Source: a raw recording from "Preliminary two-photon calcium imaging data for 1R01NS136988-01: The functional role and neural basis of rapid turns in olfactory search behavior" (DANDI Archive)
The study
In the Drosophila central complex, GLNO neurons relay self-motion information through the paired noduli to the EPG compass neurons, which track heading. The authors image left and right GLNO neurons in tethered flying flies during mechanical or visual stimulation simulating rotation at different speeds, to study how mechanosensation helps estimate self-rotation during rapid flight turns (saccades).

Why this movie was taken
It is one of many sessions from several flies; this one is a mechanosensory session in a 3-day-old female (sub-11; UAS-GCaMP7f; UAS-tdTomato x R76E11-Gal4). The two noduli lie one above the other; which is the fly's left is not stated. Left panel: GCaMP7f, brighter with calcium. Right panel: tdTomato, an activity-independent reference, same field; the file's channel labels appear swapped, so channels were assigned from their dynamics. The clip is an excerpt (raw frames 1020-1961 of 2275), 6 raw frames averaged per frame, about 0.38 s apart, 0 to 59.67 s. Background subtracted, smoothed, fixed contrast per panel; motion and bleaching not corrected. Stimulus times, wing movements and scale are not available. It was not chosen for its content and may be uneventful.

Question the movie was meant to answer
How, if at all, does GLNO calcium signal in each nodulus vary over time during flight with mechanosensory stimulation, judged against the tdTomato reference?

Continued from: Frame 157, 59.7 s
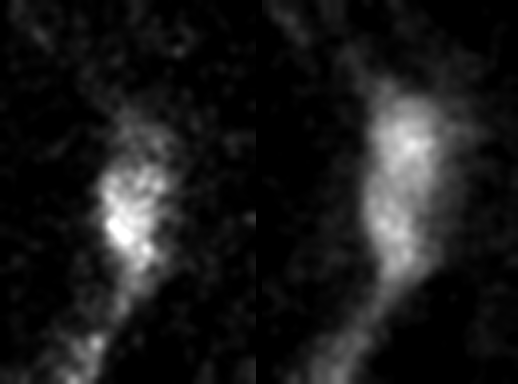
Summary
GLNO axon terminals occupy part of each of the paired noduli. In other work, they contact PEN cells (PMC9477501), which shift the EPG heading signal and whose own calcium flip-flops between the noduli as walking flies turn (PMC5440168). Here GCaMP7f reports calcium in each nodulus, and tdTomato is the reference for movement and focus.

Calcium fell in both noduli by 3.1 s. From 4.2 s it rose mainly on one side at a time, with swings as fast as a lower-upper-lower cycle in about 1.1 s (14.2 to 15.3 s). Either side could also hold the lead: the lower to 16.8 s, the upper from 19.9 to 21.4 s. A predominantly lower-side bias ran from 23.0 to 42.1 s, paused near 26.4, 29.8 and 34.8 s and interrupted by an upper burst at 37.9 to 38.3 s. After an upper burst at 42.8 s, both sides were active together around 43.6 to 44.8 and 46.7 to 47.4 s. The upper then fired alone from 48.6 s, and one-sided bursts alternated from 52.0 s, ending in a strong lower burst at 59.7 s.

This fits turn drive that switches direction, but its source is unrecorded.

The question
The movie answers this partly. GLNO calcium clearly varies in each nodulus, over fractions of a second to several seconds. In about three quarters of the active frames only one nodulus is high. The two are still only weakly anticorrelated overall (r about -0.2), because both are sometimes high or low together. Upper dominance at 20.3 and 38.3 s, lower dominance at 59.7 s and the shared low at 21.8 s show the range, while tdTomato stays substantial in both noduli. Shared changes include the fall by 3.1 s and the rise at 46.7 s. tdTomato varies by only 6 to 7% and dims slowly by under a tenth. Most of its variation copies GCaMP7f in the same nodulus by a nearly fixed amount, also in other sessions and flies, so it is probably GCaMP7f light leaking into that channel. The remaining 2 to 3% leaves little room for movement, except for a few frames such as 1.9 and 46.7 s.

The movie cannot show whether mechanosensory stimulation caused any change, which turn direction each side signals, or how responses scale with speed, because stimulus and wing records are missing.

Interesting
1. The neurite bundle brightens and dims with the lower nodulus (9.9, 59.7 s; r about 0.8), and the thin process at the opposite end follows the upper nodulus (20.3, 42.8 s; r about 0.6). Both links recur in a second session from this fly. They probably carry each side's GLNO axons, with calcium rising along them as well as in terminals; in other work GLNO axons stay on their own side (PMC6283239). Confidence is high for the bundle and moderate for the process, which is faint. Single-cell labelling or one-sided photoactivation would test this.

2. The upper nodulus often darkens during lower bursts and recovers slightly when they pause (26.4, 28.7 to 29.8 s). Opposing drive might suppress it below rest. Two other flies also tend to show a lower signal on the quiet side while the other is active. Confidence is low to moderate, because the change is small and clearance could explain part of it; at 18.0 s the upper had not yet recovered. Voltage imaging, or silencing one side's GLNO cells while recording the other, would test this.

3. Both noduli rose in the same 0.4 s step to 46.7 s, perhaps from a flight-state or mechanosensory drive unrelated to turn direction. Confidence is low to moderate, because alternation faster than the frames would look the same. Faster imaging with wingbeat records and symmetric versus rotational stimuli would separate these.

